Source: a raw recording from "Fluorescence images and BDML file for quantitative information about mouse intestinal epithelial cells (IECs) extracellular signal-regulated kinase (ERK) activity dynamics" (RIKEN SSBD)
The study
ERK activity was imaged in mouse small-intestinal epithelium, in a living mouse and in organoids, with the nuclear FRET sensor EKAREV-NLS. Organoids were filmed for a 5-frame baseline and then for 30 frames after TPA, EGF or a kinase inhibitor was added.

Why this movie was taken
It is the baseline before 10 µM BRAF inhibitor; no drug is added in this movie. It is one recording of many, and only part of the study is available. The organoid is in Matrigel with EGF/Noggin/R-spondin medium. Two-photon imaging, 840 nm. Left, grey: sensor brightness (CFP+FRET), showing nuclei. Right: FRET/CFP ratio, blue (0.88, lower ERK activity) through cyan, green and yellow to red (1.45, higher), dimmed by brightness; colours are not comparable with other movies. Top: maximum projection of 31 planes 4 µm apart, with the ratio from the brightest plane, so nuclei at different depths overlap. Bottom: plane 15 alone. 5 frames, 60 s apart, 0 to 4.0 min; 0.497 µm/pixel. Drift is not corrected, channel order is inferred, and colour outside nuclei does not report ERK.

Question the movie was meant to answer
Without added drug, what is the ERK sensor ratio in each nucleus, and does it change over 4 min?

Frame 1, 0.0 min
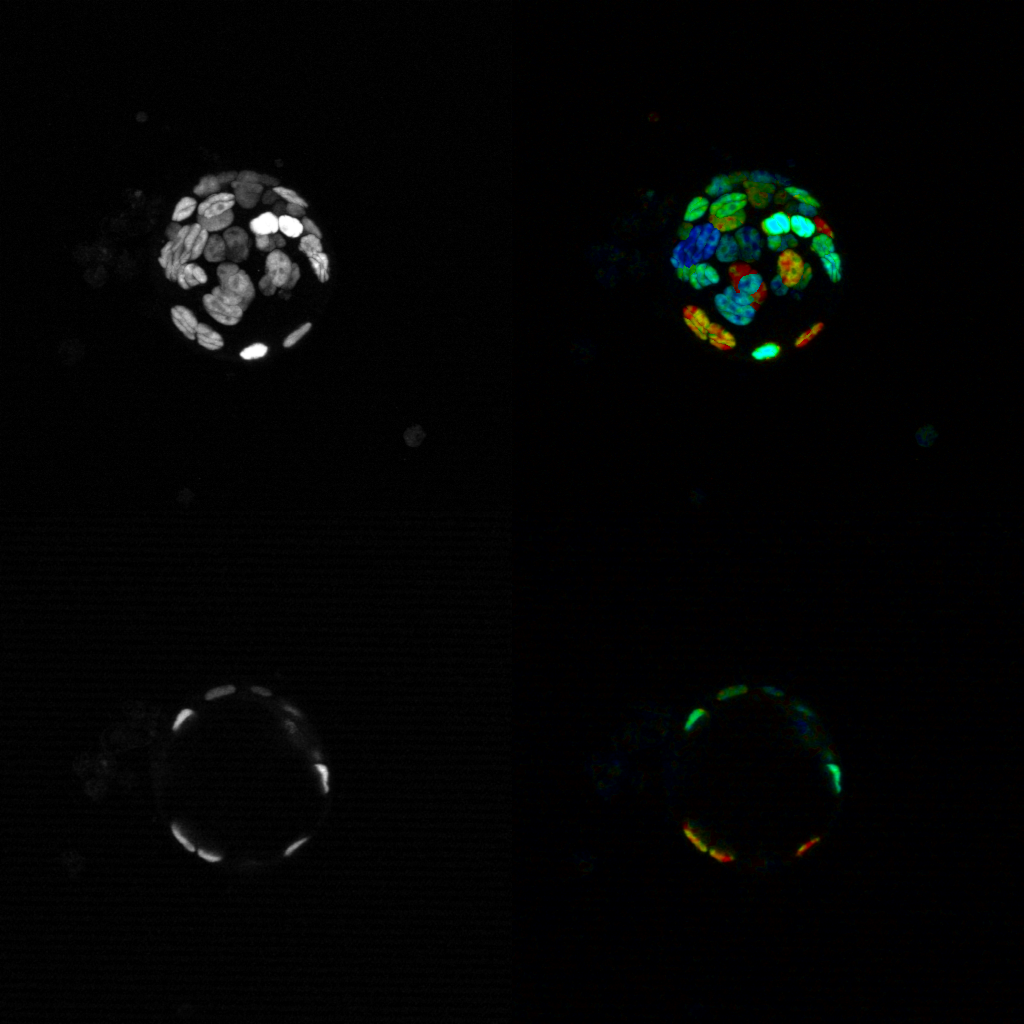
This organoid is a closed epithelial sac grown from mouse intestine, about 90 µm across. Plane 15 cuts it as a single layer of thin nuclei around a dark lumen, with no crypt-like buds. The nuclei lie flat along the wall, so the cells are probably spread thin around a distended lumen. Many nuclei are also creased, which does not itself argue for stretch: in endothelial cells, wrinkled nuclei tend to be tall and flat ones smooth (PMC12910434). Without buds or lineage markers, I cannot assign stem, Paneth or absorptive identity.

EGF in the medium normally acts through EGFR, RAS, RAF and MEK to activate ERK. In the nucleus, ERK phosphorylates EKAREV, which folds and raises FRET/CFP. The later BRAF inhibitor will test how much of this signal depends on BRAF; in other BRAF-wild-type cells, such drugs can paradoxically activate ERK through RAF dimers (PMC4812324). These frames set the undrugged reference.

At this moment ERK activity is heterogeneous although all the cells share one medium. Two adjacent nuclei on the lower wall have high ratios, near 1.33, as do single nuclei at the lower right and upper right edges. A group on the upper left flank has low ones, near 0.92, and most others lie between. The three brightest nuclei carry the most sensor, but their uniform cores at about 1.03 inside higher rims fit detector saturation, so their ERK activity cannot be read. The abrupt high-to-low boundary near the centre probably reflects nuclei overlapping at different depths. One frame cannot separate stable differences from pulses.

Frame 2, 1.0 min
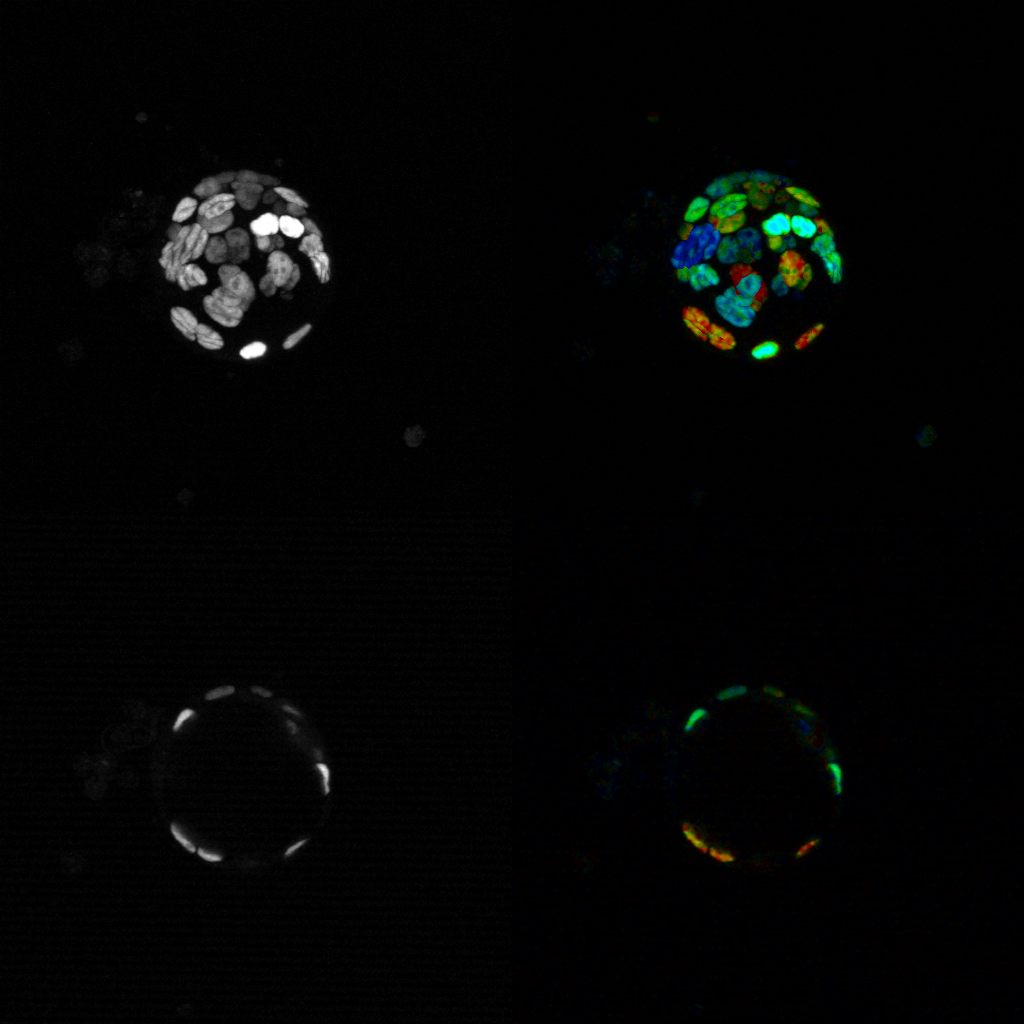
Most cells hold their own ERK level over this minute. The low-ratio group on the upper left flank stays low and the paired nuclei on the lower wall stay high. The brightest nuclei also read the same, but saturation makes them uninformative. Active ERK is continually dephosphorylated, and phosphatases also reset the sensor, so a steady ratio probably means that MEK input and phosphatase removal are nearly balanced in each such cell, at different set points. That makes the differences between these cells more than frame-to-frame noise, but ERK pulses elsewhere are slow, averaging about 27 min in cultured mammary epithelium (PMC6387119) and 47 min in mouse skin (PMC4337632), so slow pulses remain possible.

Two cells do move. The elongated nucleus at the upper right rises from about 1.14 to 1.22, and plane 15 rises with it, so ERK activation is a fair candidate there. A nucleus at the right edge, just outside the two brightest, falls from about 1.41 to 1.31; plane 15 does not sample it clearly. The lower-wall pair reads slightly higher in the projection, but plane 15 does not confirm it. Several faint nuclei near the top shift in different directions; with so little sensor signal, noise is the likelier cause. No coordinated ERK wave crosses the epithelium, and the nuclei keep their places to within about 1 µm and their flattened shapes.

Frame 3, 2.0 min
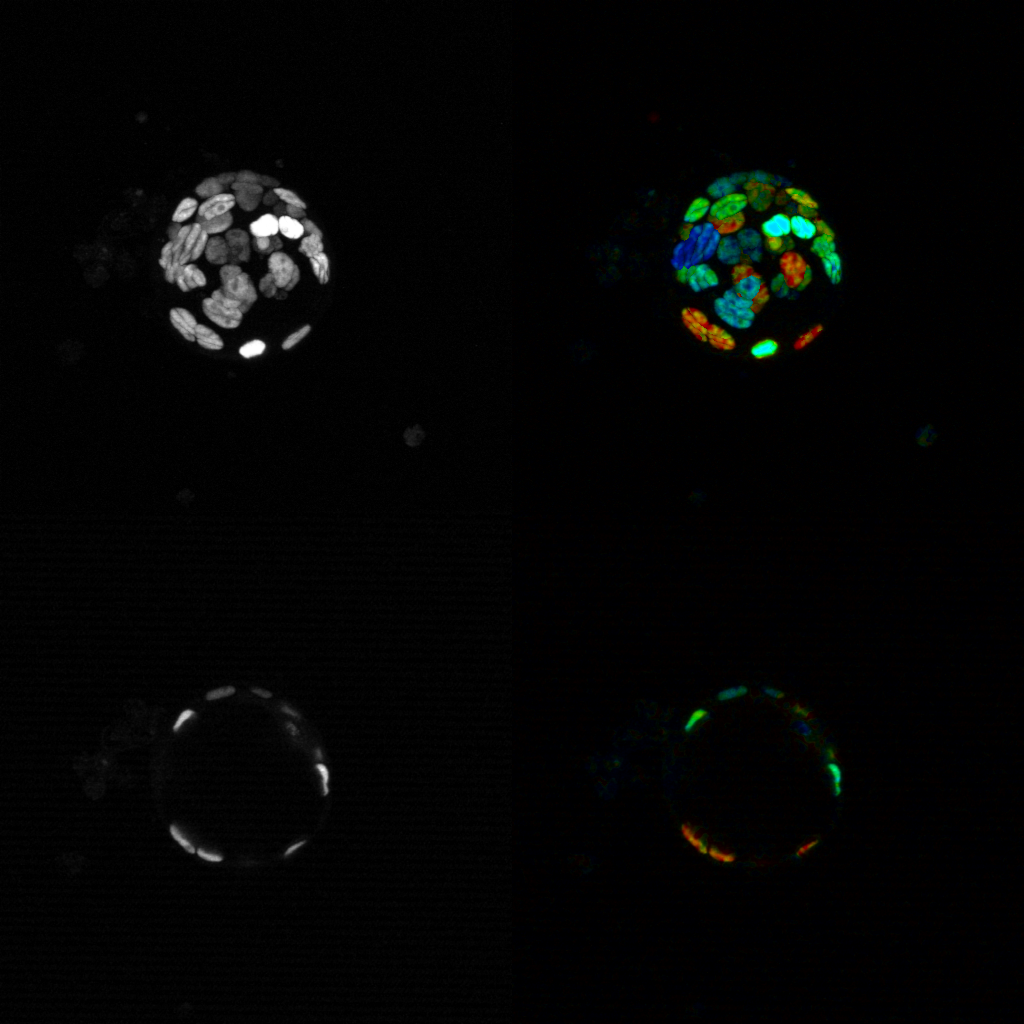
ERK activity still looks set cell by cell. The low-ratio group on the upper left flank stays low and the lower-wall pair stays high. Persistence across three frames argues further against random noise as the source of these differences, though it cannot show whether they last beyond minutes.

Several cells edge upward. The nucleus beneath the upper left wall rises most clearly, from about 1.26 to 1.36, and the large one with dark spots, probably nucleoli, from about 1.33 to 1.38; neither is clearly sampled in plane 15, so depth overlap could also explain them. The elongated nucleus at the upper right climbs again, to about 1.28, and plane 15 climbs with it. If real, MEK is probably outpacing phosphatases in these cells, perhaps early in a pulse.

Other cells fall. The right-edge nucleus drops further, to about 1.25, and the central high-ratio nuclei drop from about 1.45 to 1.35 and 1.35 to 1.32 over the parts their low-ratio neighbour does not cover. Waning ERK and a change in the depth sampled both remain possible.

No shared rise or spreading wave appears, as expected with no new stimulus. The flattened nuclei keep their neighbours but have crept by up to about 1.6 µm since the start.

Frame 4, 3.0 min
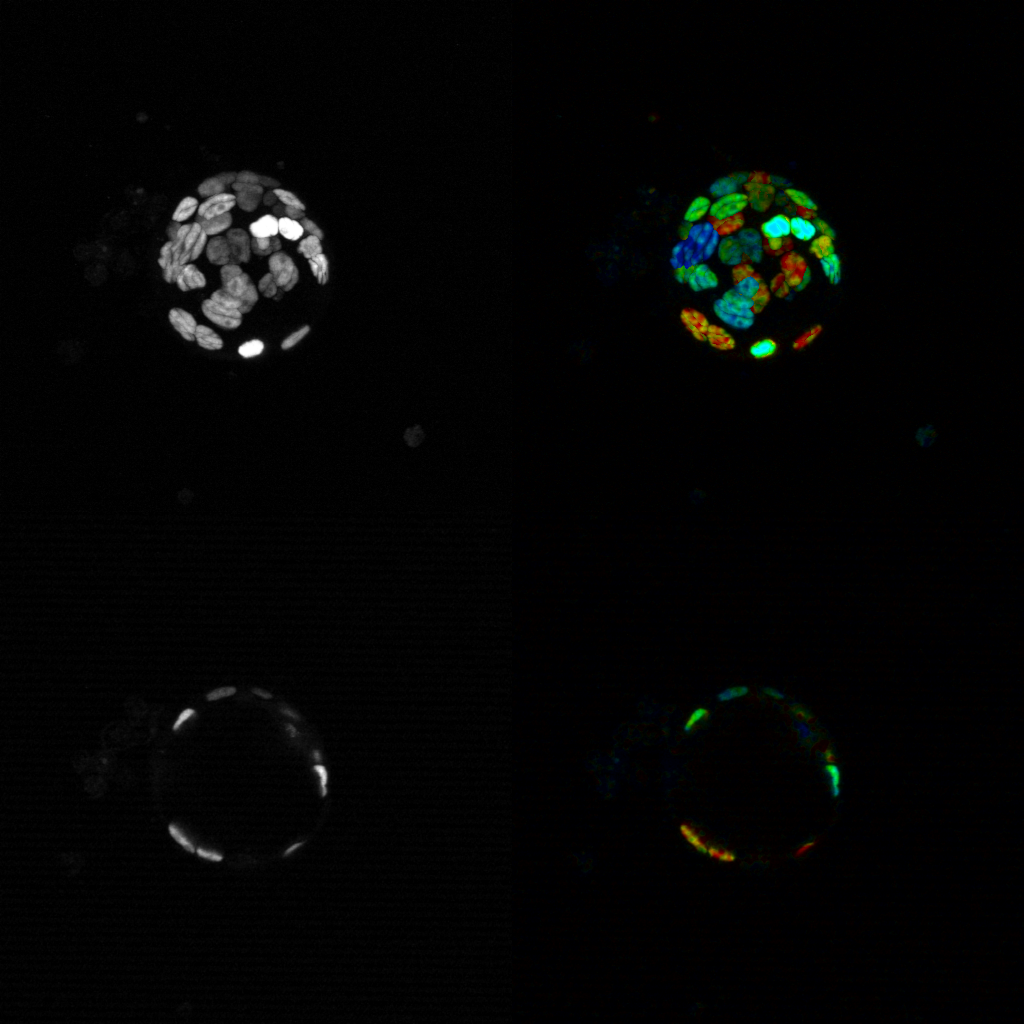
ERK activity now appears to rise in several individual cells while the best-sampled ones hold their levels. The clearest candidate is a nucleus on the right flank, which moves from about 1.14 to 1.27. Plane 15 shows that part of the wall also rising, to about 1.28, making depth overlap a less likely explanation, while the brighter cell just below stays lower. If real, MEK input has probably outpaced phosphatases in that cell, perhaps starting a pulse; the next frame must show whether it lasts.

Small, dim nuclei also read much higher: beneath the two brightest ones, beside the large high-ratio nucleus, at the top of the sac, and under the elongated nucleus at the upper right. Their gains of about 0.2 to 0.3 exceed the flicker of brighter nuclei, but weak signal and overlap make them less secure. The one beside the large nucleus has a sharp internal boundary, which fits two depths better than one cell.

The elongated nucleus turns down to about 1.19 and the right-edge nucleus keeps falling, so the changes are not all in one direction. The lower-wall pair changes little and remains high, and the upper left group remains low. The large nucleus with dark spots and the one beneath the upper left wall keep their raised ratios, so those rises were not one-frame flickers.

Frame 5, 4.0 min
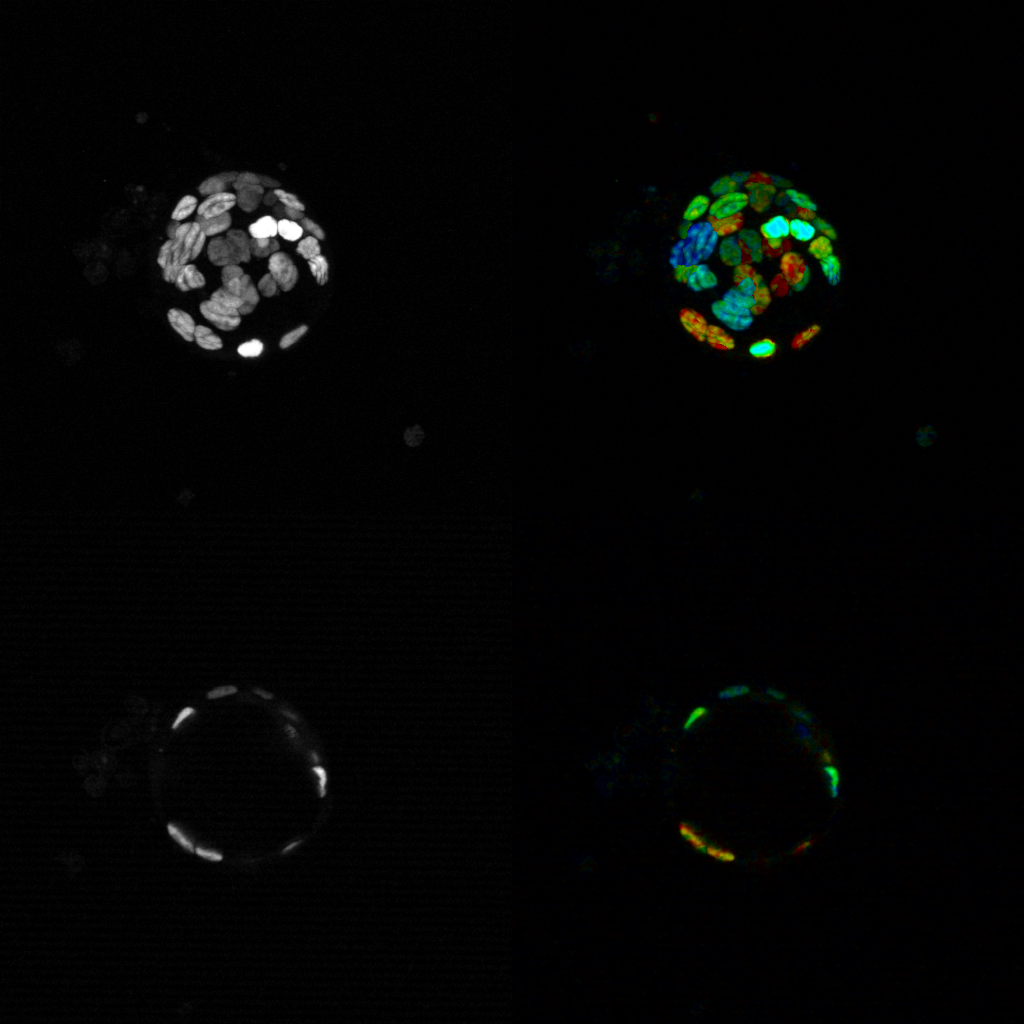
ERK activity ends the baseline much as it began in the well-sampled cells, with differences between them larger than the changes within them. The upper left group is still lowest and the lower-wall pair still high, so in those cells the balance of MEK input and phosphatase removal has probably held for four minutes. The brightest nuclei are saturated and cannot be judged.

Other cells end at a different level. The right-flank nucleus stays raised, at about 1.24 in the projection and 1.28 in plane 15, which supports a slow ERK rise there. The elongated nucleus at the upper right is back to about 1.13, and plane 15 also returns to its starting ratio, completing a rise and fall within four minutes; that is short for an ERK pulse, so motion through the sampled planes remains possible. The right-edge nucleus has fallen every minute, to about 1.15.

The small, dim nucleus beside the large high-ratio one climbs again, to the top of the scale, and a dim nucleus at the top of the sac also becomes high. Weak signal and poor sampling in plane 15 leave both unproven. The new sharp-edged high patch between two dim central nuclei fits a switch in the depth sampled.

No wave or large shared drift develops. Slower pulses remain possible, so the inhibitor's effect is best judged cell by cell against this flicker.

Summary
The intestinal epithelium forms a closed sac of thin, flattened cells around a dark lumen. In such cells, EGF in the medium normally drives ERK through EGFR, RAS, RAF and MEK while phosphatases oppose it. EKAREV-NLS reports that balance in each nucleus.

From 0 to 4.0 min the well-sampled cells kept distinct ERK levels: the upper left group stayed low, near 0.92 to 0.97, and the lower-wall pair stayed high, near 1.33 to 1.37. These steady levels probably reflect different balances of MEK input and phosphatase removal.

Other cells changed in both directions. The right-flank nucleus rose from about 1.12 to 1.27 at 3.0 min and stayed raised, in the projection and in plane 15. The elongated upper right nucleus rose until 2.0 min and was back by 4.0 min, again in both views. The nucleus beneath the upper left wall stayed raised from 2.0 min. A right-edge nucleus fell steadily from about 1.41 to 1.15, and the central high pair also declined. Several small, dim nuclei climbed from low to high. No wave crossed the epithelium.

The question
Partly answered. Undrugged nuclei span low to high sensor ratios. Most bright, well-resolved nuclei vary by about 0.05 or less over 4 min, but some nuclei change by 0.15 or more. In plane 15, dim nuclei vary about three times as much as brighter ones, so weak signal explains part of this. Plane 15 supports the right-flank and elongated-nucleus changes. Another undrugged organoid in the dataset shows equally large swings, so they need no drug.

The frames do not give a value for every nucleus: depths overlap in the projection, one plane samples few cells, and colours give only approximate ratios that stop at the ends of the scale. The three brightest nuclei are probably saturated, so their flat readings near 1.03 say little about ERK. Four minutes cannot distinguish stable ERK levels from slow pulses.

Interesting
1. The sac may be rotating slowly. By 4.0 min, nuclei have moved up to about 3 µm; rim nuclei fit a turn of about 1°, and overlapping nuclei near the centre slid about 3 µm past each other. Distant debris stayed put, but debris beside the left wall crept about 2 µm in the same sense as the turn. This could be collective migration dragging the matrix, as chick intestinal organoids rotate in Matrigel (PMC6514079), or mechanical settling. Sliding would also switch which nucleus the projection samples. Confidence is low to moderate; track nuclei in 3D for hours, with and without actomyosin inhibition.

2. Adjacent cells sometimes share ERK levels, notably the low group and the high pair, but across the sac neighbours resemble each other no more than expected by chance. The falling right-edge nucleus lies between two that rose, against a simple relay. Confidence in shared local control is low. Test spatial correlation in many organoids with clonal labels, and block EGFR-ligand shedding.

3. Flattened nuclei suggest a thinly spread wall, though their creases may mean slack nuclear envelopes. Stretch can activate EGFR and ERK through Piezo1 in other cells (PMC10530101), but cells of similar shape here differ in ratio. Confidence is low for tension and for any ERK link. Deflate or swell the lumen while imaging ERK.

